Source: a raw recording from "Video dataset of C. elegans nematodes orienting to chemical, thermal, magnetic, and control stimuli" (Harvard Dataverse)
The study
The authors film groups of wild-type (N2) day-1 adult worms on agar in chemical, thermal or magnetic stimuli and in controls, and track centroids to compare migration strategies.

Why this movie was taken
It is one of many assays, one movie each. Nominally 20-30 worms are placed together in a droplet at the centre of a 10 cm square of agar; they can crawl away only once it is absorbed, at an unrecorded time. Coils apply a 0.65 gauss field; its onset and direction in the image are unknown. Single greyscale USB-microscope view, no fluorescent marker or track overlay; worms are small bright curves that merge when clumped and may leave or re-enter the view. About the central 36 mm is seen, roughly 56 µm/pixel (inferred). 360 frames, 5 s apart, 0 to 29 min 55 s (inferred, no printed clock); body undulations are not resolved. Background subtraction leaves dark halos around clumps and dims worms that stay put for nearly the whole movie. Fixed lines, scratches or dots are taken as plate features, reflections or pen marks.

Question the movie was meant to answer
How do the worms' positions change over the recording, and do their paths show any shared direction?

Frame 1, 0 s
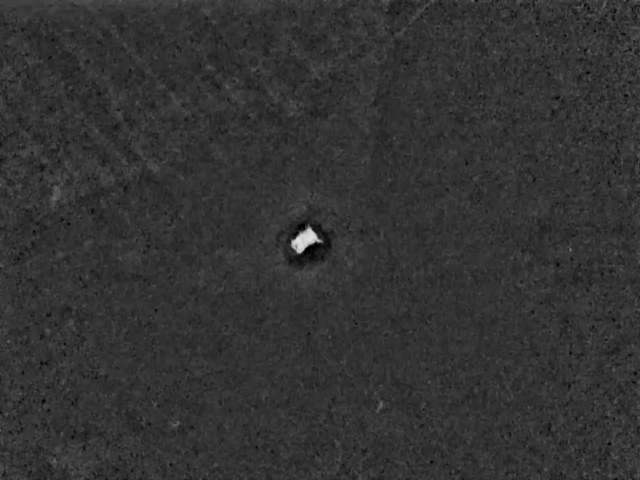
The worms are still gathered in a single clump at the release point, and none can be made out crawling on the surrounding agar. The clump is only about 2 mm across, barely two adult body lengths, so individuals cannot be counted. The short points at its edge are probably heads or tails of worms on the outside. The likeliest restraint is the droplet, because surface tension pulls wet worms together and swimming gives little net travel. One frame cannot show whether liquid remains or how much the worms are moving.

Each day-1 adult is about 1 mm long and crawls by passing dorsoventral bends along its body-wall muscles, pushing against agar grooves held by a thin water film. In other work, worms steer by mixing forward runs with reversals and sharp omega turns, and by gradually curving their runs. Sensory neurons bias both. Magnetic orientation has been reported to need the AFD neurons, though that claim is disputed.

The experiment asks whether a 0.65 gauss field gives the dispersing worms a common heading. Without a shared cue, they should spread more or less evenly around the start. This compact origin makes later displacements easy to read, but so far no direction has been expressed.

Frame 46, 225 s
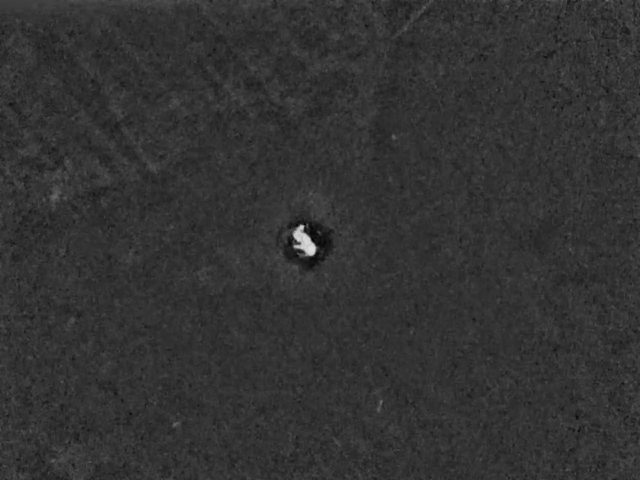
The worms are active but still held at the release point. Their clump takes a different outline each time it is seen, short projections appearing and vanishing around it, yet it stays about 2 mm across and in place. This supports the earlier droplet reading: on open agar, adults typically crawl at 0.1-0.2 mm/s, so in 225 s a free worm could have covered centimetres.

Probably the worms are thrashing in residual liquid, where surface tension pulls them together and gives their bends little grip. Mutual entanglement, or crawling beneath a shared water film, could look similar. The clump is now elongated, with dark gaps between finger-like parts that are probably individual bodies, but it was compact again after earlier extensions, so this is not yet dispersal.

One worm probably reached out at 105-120 s. A slender projection left the clump, a small bright part showed just beyond its reach, nearly 2 mm from the centre, at 110-115 s, and all of it had drawn back by 125 s. The clump's changing long axis reflects jostling, so no shared heading can be read.

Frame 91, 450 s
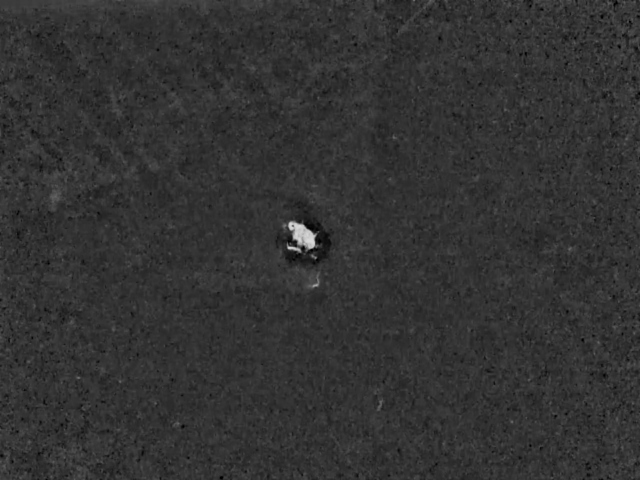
The first worm has left the group. A thin, sharply bent body about 1 mm long, the size of an adult, lies on open agar about 2.5 mm from the clump's centre. It emerged from the clump's margin at 440-445 s and moved outward at 0.1-0.15 mm/s, which is ordinary crawling, so this worm has grip. Its bend could be a turn or an ordinary body wave.

The other worms remain at the release point, but more loosely. One body lies almost detached beside the clump, and another seems curled into a small loop at its edge. An earlier attempt failed: from 315 s a worm stretched out to about 2.5 mm on the other side, and by 345 s it had been drawn back. Probably the liquid is thinning as the agar absorbs it, weakening the capillary hold and giving bodies grip; a strong worm escaping a persistent film or tangle could look the same.

One departure cannot reveal a shared heading, since the exit point may simply reflect where that worm lay.

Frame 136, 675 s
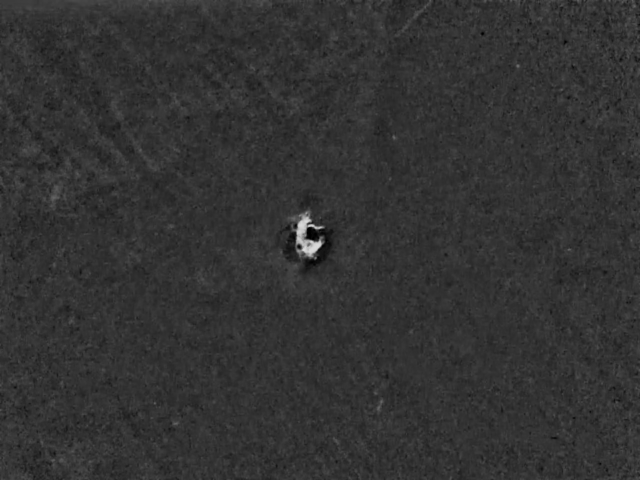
The group is still held, and the first departure did not last. The worm that left at 445 s reached just over 3 mm from the centre by 460-465 s, then curved around the group at about 0.2 mm/s, more than half a circuit, and merged with the opposite margin by about 500 s. It was therefore crawling freely, and it came back by a curved run rather than by a simple reversal. From 475 s it kept to the clump's margin, which would fit a worm held along the rim of a water film, although a turning run alone could do the same.

Other worms keep probing outward. One stretched from the group at 625-640 s, lay fully separate and hooked nearly 3 mm out at 645-650 s, and was back by about 660 s. The group has now opened into a hook about 3 mm long around a worm-free gap, suggesting looser packing. N2 adults are known to be largely solitary (PMC6522220), so social attraction is a weak explanation; a remaining meniscus probably draws emerging bodies back.

Several later extensions leave the side opposite the first exit, but none becomes a lasting path, so no shared heading appears.

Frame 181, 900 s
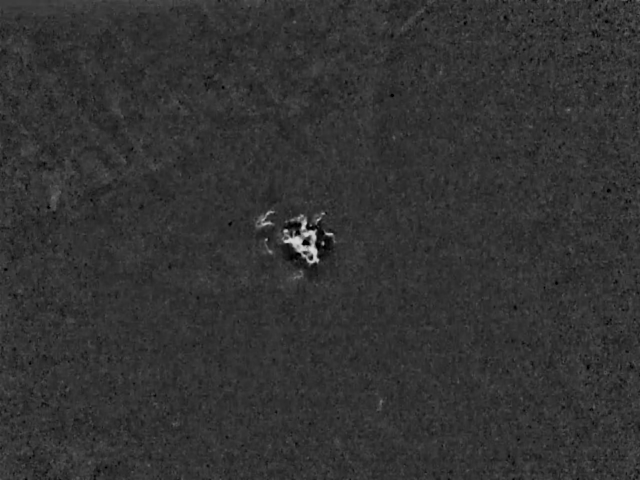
The group is loosening, and several worms now lie outside it at once, which suggests that the hold at the release point is weakening. Until about 825 s bodies mainly rearranged within the same patch or lay along its margin. From about 840 s the remaining mass opened into a mesh of bodies, and at 855-875 s one adult-length worm lay nearly 3 mm from its centre. By 880 s it was back against the near margin, so this exit failed as the earlier ones had.

Three bodies, two of them touching, now lie 2-2.5 mm out on one flank, where worms had reached out at 885-895 s in a chain still joined to the group. A fainter one lies on an adjacent side, and two more are near the opposite margin. Probably the film has thinned enough that capillary bridges between worms break while each body keeps its own thin meniscus, pressing it onto the agar and giving its bends grip.

More worms are on one flank, but exits occur on several sides and could reflect uneven drying, so no shared heading is established.

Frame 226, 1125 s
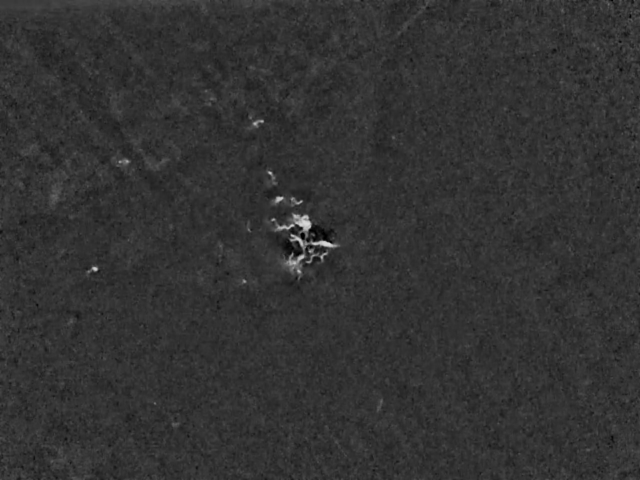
The worms have now begun sustained dispersal. One left the group at 935 s and crawled away at nearly 0.2 mm/s, reaching the edge of view 13 mm out by 1000 s; it is the first not to be pulled back at once. Another circled 4-5 mm out from 975 s and was back by about 1020 s, while most worms stayed together. From 1045 s several more ran out, and by 1125 s two lay 11-12 mm away, with others at 4-7 mm. They crawl at about 0.12-0.2 mm/s, with stalls: one stood about 8.5 mm out for half a minute. Others went only 3 mm before turning back.

Probably enough water has soaked in that propulsion exceeds capillary pull. The remaining group is a branched network, with wavy bodies at its edge suggesting crawling grip and thick strands suggesting worms still held side by side.

Most far-travelling worms occupy a broad sector spanning two adjoining sides, while the opposite ground is nearly empty. One of them had come in from the edge at about 1080 s, perhaps the first leaver returning, so a worm's place does not always show its heading. A magnetic response is possible, but uneven drying, another gradient or worms following one another could also produce this, and headings remain widely spread.

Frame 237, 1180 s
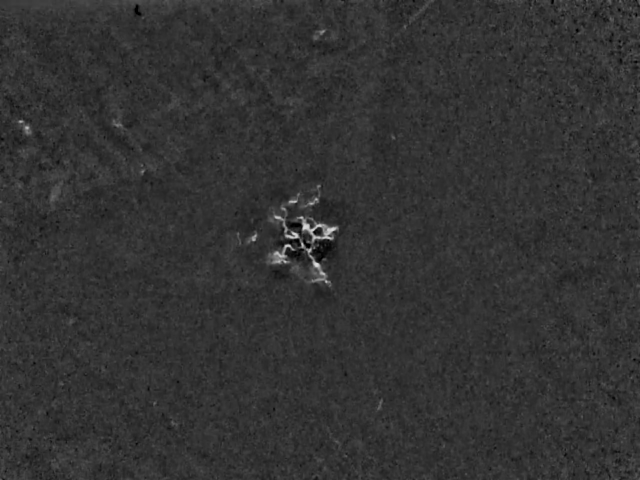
Dispersal is now real but uneven: some worms make long runs while others turn back. The worm farthest out on one flank kept a nearly straight course at about 0.2 mm/s until it reached the edge of view around 1150 s and was gone by 1160 s. That brisk crawling means film no longer limits worms out there. Another ran out to 12 mm in the minute before 1180 s, and one paused for about 15 s some 14 mm out before going on.

A further worm arced along an adjoining edge, changing heading gradually, which resembles a curved run. At least two others, several millimetres out, appear to have headed back toward the group between 1150 and 1170 s. They may have reversed or turned as part of local search; capillary pull is unlikely at that distance.

The remaining bodies form an open network, probably linked by thin menisci, with arms on several sides. Free worms still occupy the same broad sector and the opposite ground stays empty, but diverging and returning paths argue for a shared exit side more than a shared heading.

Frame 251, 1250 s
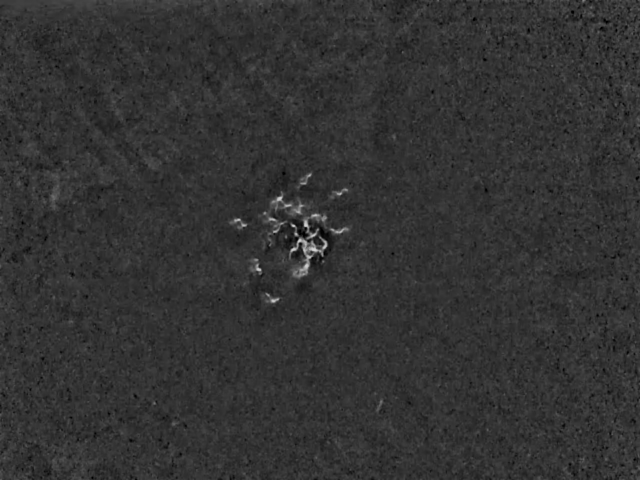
The group drew in and then opened again, so dispersal is coming in bouts rather than as a steady outflow. The farthest worms were last seen heading for the edges and were gone by 1205 s; most probably crawled out of view, though one inner worm is unaccounted for. Over the same period, bodies 2-3 mm out at 1190 s rejoined the group, which stayed compact until about 1225 s. By 1250 s worms had spread again, several lying singly up to 4 mm from the centre.

Returning within 15 s needs only ordinary crawling speed. Clustered reversals, perhaps from contact or plate vibration, or a patchy film turning worms back could explain it. Wavy outer bodies suggest effective crawling, while the core remains a contacting network.

Worms now also lie on the flank opposite the first long runs, so "opposite ground stays empty" no longer holds. This wider spread weakens the case for a shared heading, though these worms have not travelled far.

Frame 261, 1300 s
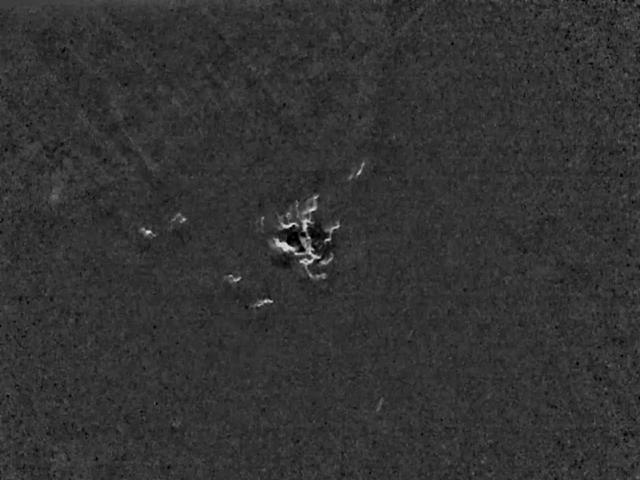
The worms have begun a second bout of outward runs. Much of the spread at 1250 s did not last: by 1275 s most outlying bodies had drawn in, but one worm stayed 4-5 mm out on one flank. That worm set off from about 1280 s, and another left the group close behind it, almost in file and about 2 mm apart; they lie 7-9 mm out by 1300 s. Both move at nearly 0.2 mm/s, so both have full crawling grip.

The second may be following a track in the water film, or both may simply have used the same exit. Two more worms lie 4-5 mm out on an adjoining side. One had waited there since about 1260 s and made no net progress after 1290 s, perhaps because it turned or reversed; the other is drawing level with it and still advancing. A fifth, nearly 5 mm out, appears to have run off at more than a right angle to the leading pair.

Four of these five share a broad sector, but the diverging fifth and the small number leave a common heading unproven. Most worms remain in the contacting network.

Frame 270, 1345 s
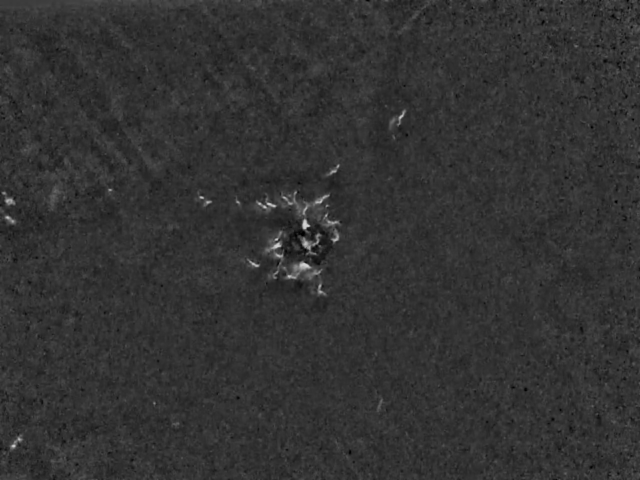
The second bout has become a larger outflow, and the contacting network is breaking into separate clusters and single worms around its rim, so the hold among worms is probably weakening further. The leading pair crawled on at about 0.2 mm/s to the edge of view; the follower caught up, and they now lie abreast. On the adjoining side, the worm that had kept advancing ran on to about 11 mm, curving steadily across toward the pair's side of the plate, while its paused neighbour was no longer out by 1305 s and probably went back to the group. By 1345 s several more strung out in a loose file on the pair's flank, perhaps sharing an exit or moist tracks.

The diverging fifth worm stalled at about 1310-1320 s, moved back slightly, then left on a new heading, which fits a reversal or sharp turn followed by a run. Another worm is starting out behind it. A worm also entered from a far corner, showing that animals beyond view can return.

Exits are increasingly biased toward one flank, but headings still diverge, and following or uneven drying could explain the bias without magnetic steering.

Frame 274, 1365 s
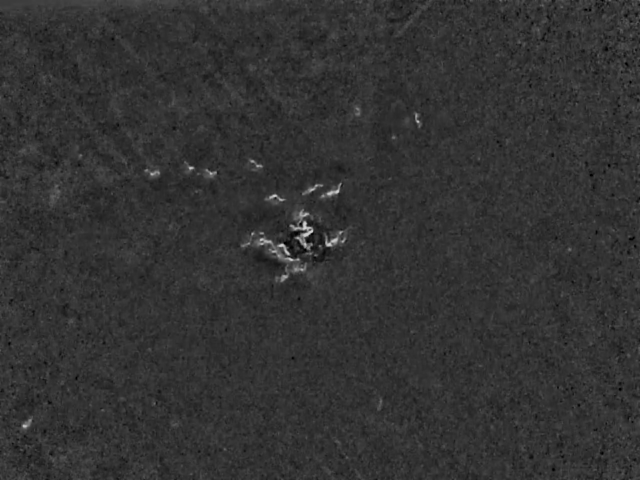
The outflow now forms two diverging streams while the remaining group keeps fragmenting. The leading pair left view by about 1355 s. Behind it, at least four worms of the loose file crawled on, the foremost about 9 mm from the release point and making roughly 0.15 mm/s. These worms now cross ground about 1.5 mm to one side of where others were at 1345 s, which weakens the idea of one shared moist track; a common exit or similar headings fit better.

On the adjoining side, the front worm slowed to about 0.05 mm/s and is now sharply bent, perhaps turning. The worm behind it kept up nearly 0.2 mm/s but veered away, so it is not simply following. Two more lie side by side nearer the group, advancing slowly.

The group has split into a core and peripheral clusters, probably as menisci break. Bodies briefly outside its far margin did not run off. Both streams depart from the same half of the plate, yet their headings differ by roughly a right angle or more: a biased exit without one common heading.

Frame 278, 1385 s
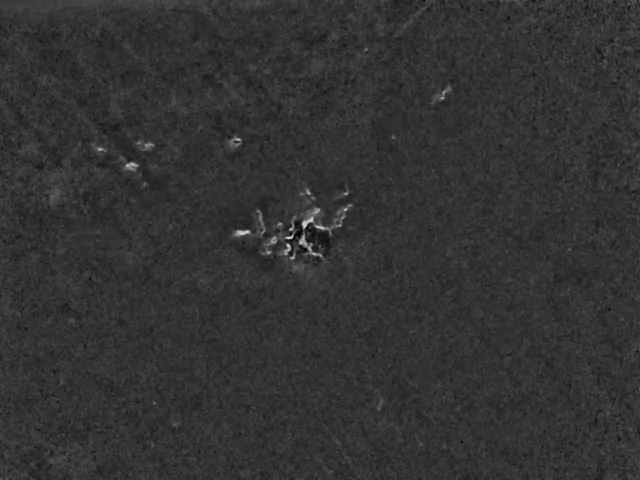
The outflow is losing coherence: the worms in the stream slow, turn and in one case head back, so this looks more like individual search than steering to a shared bearing. The file's two leading worms stalled about 10 mm out and came together at about 1380 s, while the worm behind kept crawling at nearly 0.2 mm/s. The worm that had curved across from the adjoining side, farther out, turned at about 1370 s and moved back toward the group at about 0.12 mm/s. Nearer in, two worms were running outward about 1 mm apart at 1375-1380 s; a single compact, looped body now lies between their last places, so they have probably met, though one may be hidden or turning alone.

On the adjoining side, the bent front worm backed up slightly, then ran off at about 0.17 mm/s, supporting the earlier suggestion of a turn. The side-by-side pair made no lasting progress and fell back toward the rim.

The core shrank from its far side, then reopened into a branched network, so capillary contact probably still links many worms. The exit bias persists, without a common heading.

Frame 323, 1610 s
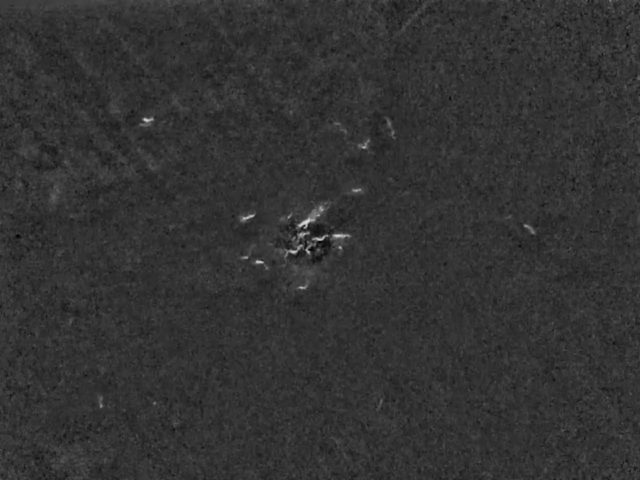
The worms are now leaving in more directions, and many also turn back, so the exit bias I described is weakening. From about 1395 s worms travelled out between the two earlier streams, several in a loose column by 1450 s, reaching about 12 mm by 1500 s. From 1520 s one crawled off on the flank opposite the first file, at 0.1-0.14 mm/s, to about 13 mm. Another reached nearly 15 mm across ground that had been almost empty, speeding up to about 0.15 mm/s after a stall at 1535-1555 s.

At the same time a worm came back on that opposite flank, from about 13 mm at 1535 s to under 7 mm by 1580 s, at about 0.2 mm/s, passing the outgoing one at close range near 1570 s. One more entered from the first file's edge at about 1490 s and worked inward to about 10 mm by 1595 s. Most far worms still occupy the original half of the plate.

Exits from newly used sides would fit agar that dried unevenly at first and now allows crawling all round, though simple random search would also spread worms this way. The core still regroups and reopens, but by 1610 s it is a smaller, looser patch of wavy single bodies, so fewer probably remain bound by menisci. These widening departures and returns argue against a common heading, but a weak magnetic bias cannot be excluded without the field's direction.

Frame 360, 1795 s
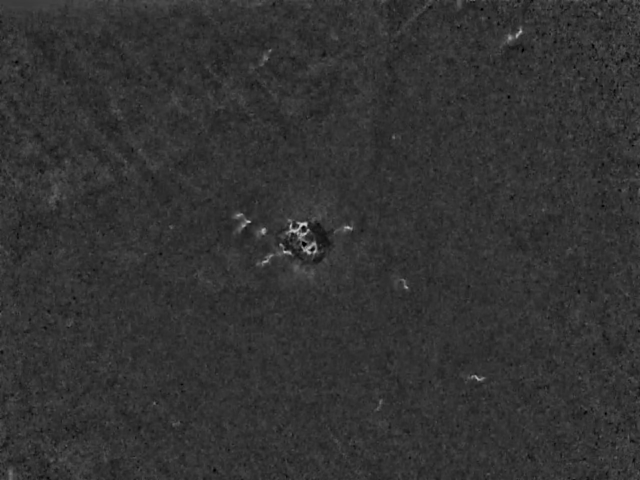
The movie ends with incomplete dispersal and no shared heading, as free worms leave, curve and return while others remain grouped at the release point. The worm about 13 mm out on the flank opposite the first file came back nearly 3 mm by 1650 s, then went out again over nearly the same ground and reached the edge of view by 1725 s, consistent with a reversal followed by a run. Another crawled away on the first file's flank at about 0.15 mm/s and left view by about 1775 s. A third curved from one side toward a far corner at about 0.1 mm/s.

The worms have now used even the emptiest ground. One left the group at about 1615 s, ran straight across it at about 0.15 mm/s to 12 mm by 1675 s, then arced nearly half a circle near the edge of view before stalling and turning from about 1740 s. On the opposite side, a worm seems to have lingered 10-13 mm out from about 1680 s and was heading inward at the end. Such loops fit local search better than steering to one bearing.

The remaining bodies again form touching loops, but they are fewer: the group covers only about half the area it did near 1300 s. Residual moisture probably still links them, although contact or damaged agar could also retain them. The early exit bias remains unexplained, and weak magnetic bias cannot be tested here without the field's direction, full tracks and controls.

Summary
The worms were first held together, then dispersed unevenly. From 0 to about 930 s they stayed at the release point, changing the clump's outline while early exits (315-345, 445-500, 645-660, 855-880 s) failed to last; the 445 s worm crawled more than half way round the group before rejoining it. The likeliest restraint is droplet liquid: surface tension pulls wet bodies together until the agar absorbs enough water for each worm's bends to grip. The opening of the clump into a hook (675 s) and then a branched network (1125 s) fits this, but liquid was never seen directly.

The first lasting departure began at 935 s and reached the edge of view by 1000 s; a wider outflow followed from about 1045 s. Free worms crawled at about 0.1-0.2 mm/s, in runs broken by stalls, turns and returns. The group drew in around 1205-1225 s and reopened by 1250 s. A larger outflow from 1280 s formed two diverging streams by 1365 s, which lost coherence by 1385 s. From about 1395 s worms used more sides, and several came back toward the group or in from the edge. At 1795 s a looped group, about half its former area, still remained, with a few free worms scattered around it.

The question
The movie answers this partly. Positions change clearly: one clump at 0 and 675 s, local spread at 1250 s, long runs at 1365 s, and scattered worms plus a residual group at 1795 s. Early paths do share a broad direction. Bearings where tracks crossed 8 mm were clustered up to 1400 s (11 crossings, mean vector length 0.80) and looser afterwards (11, 0.46). Yet the two streams at 1365 s diverge by a right angle or more, and paths then curved or turned back, so this is a biased exit side rather than one common heading.

Other movies of the dataset do not settle the cause. A field-cancelled control showed no clustering (14 crossings, 0.09) and a sham-current control little (12, 0.33). A second field movie, with a similar streaked background, favoured the same side of the view (16, 0.75); two more field movies gave too few crossings to judge. This fits a magnetic response, but equally a shared plate, light or heat asymmetry. Field direction and onset are unknown, track fragments may count a worm twice, and worms leaving together are not independent. Replication studies also disagree on whether worms sense such fields (PMC4525075, PMC5898909, PMC9985618).

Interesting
First, the outflow was interrupted by one clear lull (about 1205-1240 s), when the far worms had left view and nearer ones had drawn in. Contact, vibration or a patchy water film could synchronise reversals, but one lull could also be chance. Record vibration and film thickness, and compare reversal timing in grouped and single worms.

Second, two worms left in file and later lay abreast (1285-1345 s), the leader having waited 4-5 mm out since about 1260 s. They may follow moist grooves or secreted cues, or merely share an exit. Confidence in following is low, since later worms crossed ground about 1.5 mm away, and a study of worms placed one after another on the same plate found no correlation between their paths (PMC3818405). Release worms one at a time onto fresh or pre-crawled agar, and test pheromone-deficient *daf-22* worms as track-makers.

Third, touching loops persist at 1795 s, long after other worms crawled freely. Residual menisci, damaged agar or contact-induced slowing could retain them. The field is probably not needed for the long hold: worms in the field-cancelled control also stayed mostly clumped until about 1100 s. Vary droplet volume and drying time, image at higher magnification, and place dry-transferred worms on the emptied site.

